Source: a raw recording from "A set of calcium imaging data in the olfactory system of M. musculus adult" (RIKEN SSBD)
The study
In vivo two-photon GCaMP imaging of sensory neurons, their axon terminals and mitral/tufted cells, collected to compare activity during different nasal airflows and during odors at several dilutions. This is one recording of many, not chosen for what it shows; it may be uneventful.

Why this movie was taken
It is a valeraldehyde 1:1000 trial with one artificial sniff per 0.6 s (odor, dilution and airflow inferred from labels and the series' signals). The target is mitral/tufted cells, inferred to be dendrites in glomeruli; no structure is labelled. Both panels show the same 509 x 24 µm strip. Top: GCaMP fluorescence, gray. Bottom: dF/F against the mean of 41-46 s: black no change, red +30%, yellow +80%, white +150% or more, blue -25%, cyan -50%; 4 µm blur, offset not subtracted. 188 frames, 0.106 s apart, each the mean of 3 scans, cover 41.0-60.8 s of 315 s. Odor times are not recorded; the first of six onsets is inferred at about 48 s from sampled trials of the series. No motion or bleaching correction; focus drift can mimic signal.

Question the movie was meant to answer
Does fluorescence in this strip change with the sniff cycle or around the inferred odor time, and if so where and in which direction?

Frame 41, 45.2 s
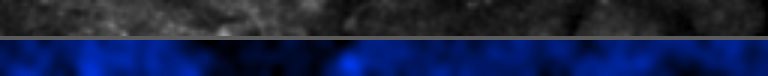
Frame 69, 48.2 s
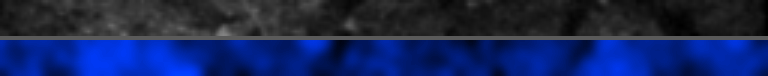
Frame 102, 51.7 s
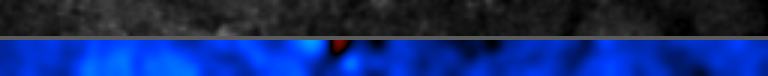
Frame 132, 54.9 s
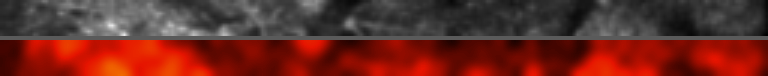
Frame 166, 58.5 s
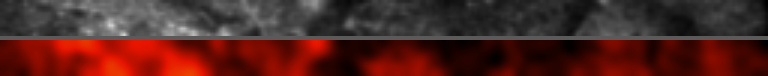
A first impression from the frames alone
Sniff-locked signal drops out and returns region by region, latest where the large response was strongest. Seen: at the near end the response expected near 50.8 s is missing, the one near 51.4 s is weak and the one near 52.0 s is clear again, at about the old phase. The patch, least excited, keeps a reduced rhythm throughout. The near end and far side return at 52.0 s, and the most excited tissue past the middle rejoins fully only by 52.7 s. This order follows response strength, whereas undershoot depth does not, so rhythm loss and undershoot may be two processes. Inference: strong stimulation may briefly silence the airflow response of the same sensory neurons (adaptation or depolarization block), or presynaptic inhibition may gate their release, separately from inhibition of the tufts.

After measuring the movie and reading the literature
Strongest odor response costs one extra sniff
After one strong smell, most of this strip of mouse olfactory bulb nearly missed one beat of its sniff rhythm, while the one region that had responded most nearly missed two; why is untested.

The tests that would decide the claim are missing. The excerpt shows one of six odor presentations, and there is no dilution series and no imaging of sensory axon terminals. What follows is one event in one region.

Before the odor the whole strip brightens once per artificial sniff, every 0.599 s. After the first odor, the beat near 50.8 s is nearly absent at the near end, the far side and the tissue just past the middle (7-17% of normal); the patch keeps 42%. At the next beat, near 51.4 s, the near end, patch and far side regain 75-91%, or 90-109% with detrended fits, but the mid region stays at 19%. In narrow columns the beat is below half size in 38 of 38 inside mid and 0 of 90 outside, whichever display decoding is used and in both halves of the strip. Mid had the largest odor peak, 6.1-fold above baseline.

So the first reader was right that the most excited tissue returned last, but several measurements go against the wider reading. Outside mid, return does not follow response size (+0.40). The 51.4 s beat is close to normal elsewhere. Undershoot is related to return: deeper undershoot goes with a better beat (-0.79 overall, -0.62 outside mid). The later beats are 12-29 ms early. In the continuous-airflow trial mid's minimum is latest and its rise is last in noise units, but by fraction of baseline it is not last, and it reaches 90% of baseline before the near end and patch.

Could the data handling make this? Display scaling, clipping, saturation and lateral drift do not account for it. Averaging three scans per frame acts equally on all regions and on the pre-odor beats. One doubt remains: spots in mid stay bright through the gap, and its pattern then matches its pre-odor trough pattern less well (0.77 against 0.92-0.97 elsewhere). Leftover odor calcium or a local focus change could contribute.

The cause is untested. Post-excitatory inhibition in the bulb, presynaptic inhibition and sensory-neuron adaptation all remain open, and the movie does not show that rhythm loss and undershoot are separate processes. The nearest paper opened, PMC7198493, reports sensory-neuron silencing after strong stimulation, for seconds in OMP knockouts. What is left as new is one region's extra missed sniff in tuft calcium. The probable source paper and the odor-afterimage paper could not be read, so either may already show it.

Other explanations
1. Sensory-neuron adaptation or depolarization block (~20%). For: the loss is in the most excited region; odor and mechanical responses are described as sharing a cAMP cascade. Against: in that paper silencing for seconds after one puff is in OMP knockouts, while heterozygous cells returned quickly; no graded order outside mid; no terminals imaged.
2. Presynaptic inhibition or depression at terminals (~20%). For: reviewed paired-pulse depression relieved by GABA antagonists and mostly intraglomerular control would fit sharp edges. Against: not measured.
3. Residual odor calcium in mid masking or reducing the beat, including indicator nonlinearity (~15%). For: persistent bright spots and pattern correlation 0.77. Against: the mean is at the normal trough level, and the loss is in 38/38 columns, not only near the spots.
4. Airflow interrupted at valve closure: possible for the common loss at 50.8 s (~10%); unlikely for mid's 51.4 s loss (<3%), because 0 of 90 outside columns lost that beat.
5. Focus drift or motion (~5%). Lateral shift is 0 px and the gap pattern is kept outside mid (0.92-0.97), but the lower 0.77 in mid means a local change there is not excluded; axial position is not recorded.
6. Saturation or clipping (<2%): zero-clipped pixels in the gap at most 0.44% of any region.
7. Residual odor in the air probably enlarges beats after 52 s; it cannot by itself remove one.

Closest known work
Nearest opened: PMC7198493 (passages). Same: sensory neurons go quiet after strong odor or mechanical stimulation. Differs: seconds-long silencing in OMP knockouts in slices; no bulb output and no beat-by-beat record after an odor. Left as new here: one region's extra missed sniff in tuft calcium, n = 1, cause unknown.
PMC8369031 (passages): adaptation and terminal paired-pulse depression; no airflow beats lost after odor in the passages read.
PMC7378796 (passages): sniff-locked calcium in OSN terminals and mitral/tufted cells; not after odor.
PMC13116878 (passages): airflow-driven basal activity differs by glomerulus; not after odor.
PMC6045664 (passages): Ano2 limits OSN spikes at strong drive; during odor.
PMC4672005 (passages): mitral/tufted adaptation across sniffs; during odor.
PMC6397952 and PMC8127944 (passages): history dependence and plume tracking; no regional dropout found.
PMC7335155 (passages): OSN odor interactions; relevant to locus only.
Not read: Patterson et al. 2013 odor afterimage (PMC3761593), known only from a citation in a check and not in the open collection; potentially close.

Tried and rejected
Rejected: 'return order follows response strength' as a graded rule (+0.40 outside mid over 23 columns; the strip-wide -0.44 comes from mid alone). Rejected: 'the 51.4 s beat is weak at the near end and far side' (75-109%). Not supported: 'undershoot is unrelated to return' (-0.79, -0.62).
Corrected from my earlier version: mid's undershoot is 10-28%, not 10-20% in most columns; near's is 34-46%; the continuous trial does not clearly repeat the order; phase advances 12-29 ms.
Processing checks: raw gray, gamma-inverted and stronger inversion all give 38/38 and 0/90, so display scaling does not produce it. Averaging of 3 scans per frame and smoothing could blur a 0.6 s beat but would do so equally in all regions and before the odor, and the regular mid beat is recovered there (11.9 +/- 1.0 units). The excerpt holds only the first of six presentations, so a one-off cannot be excluded.
Positive control: 11 pre-odor mid beats, 0.68-1.35 of their mean.

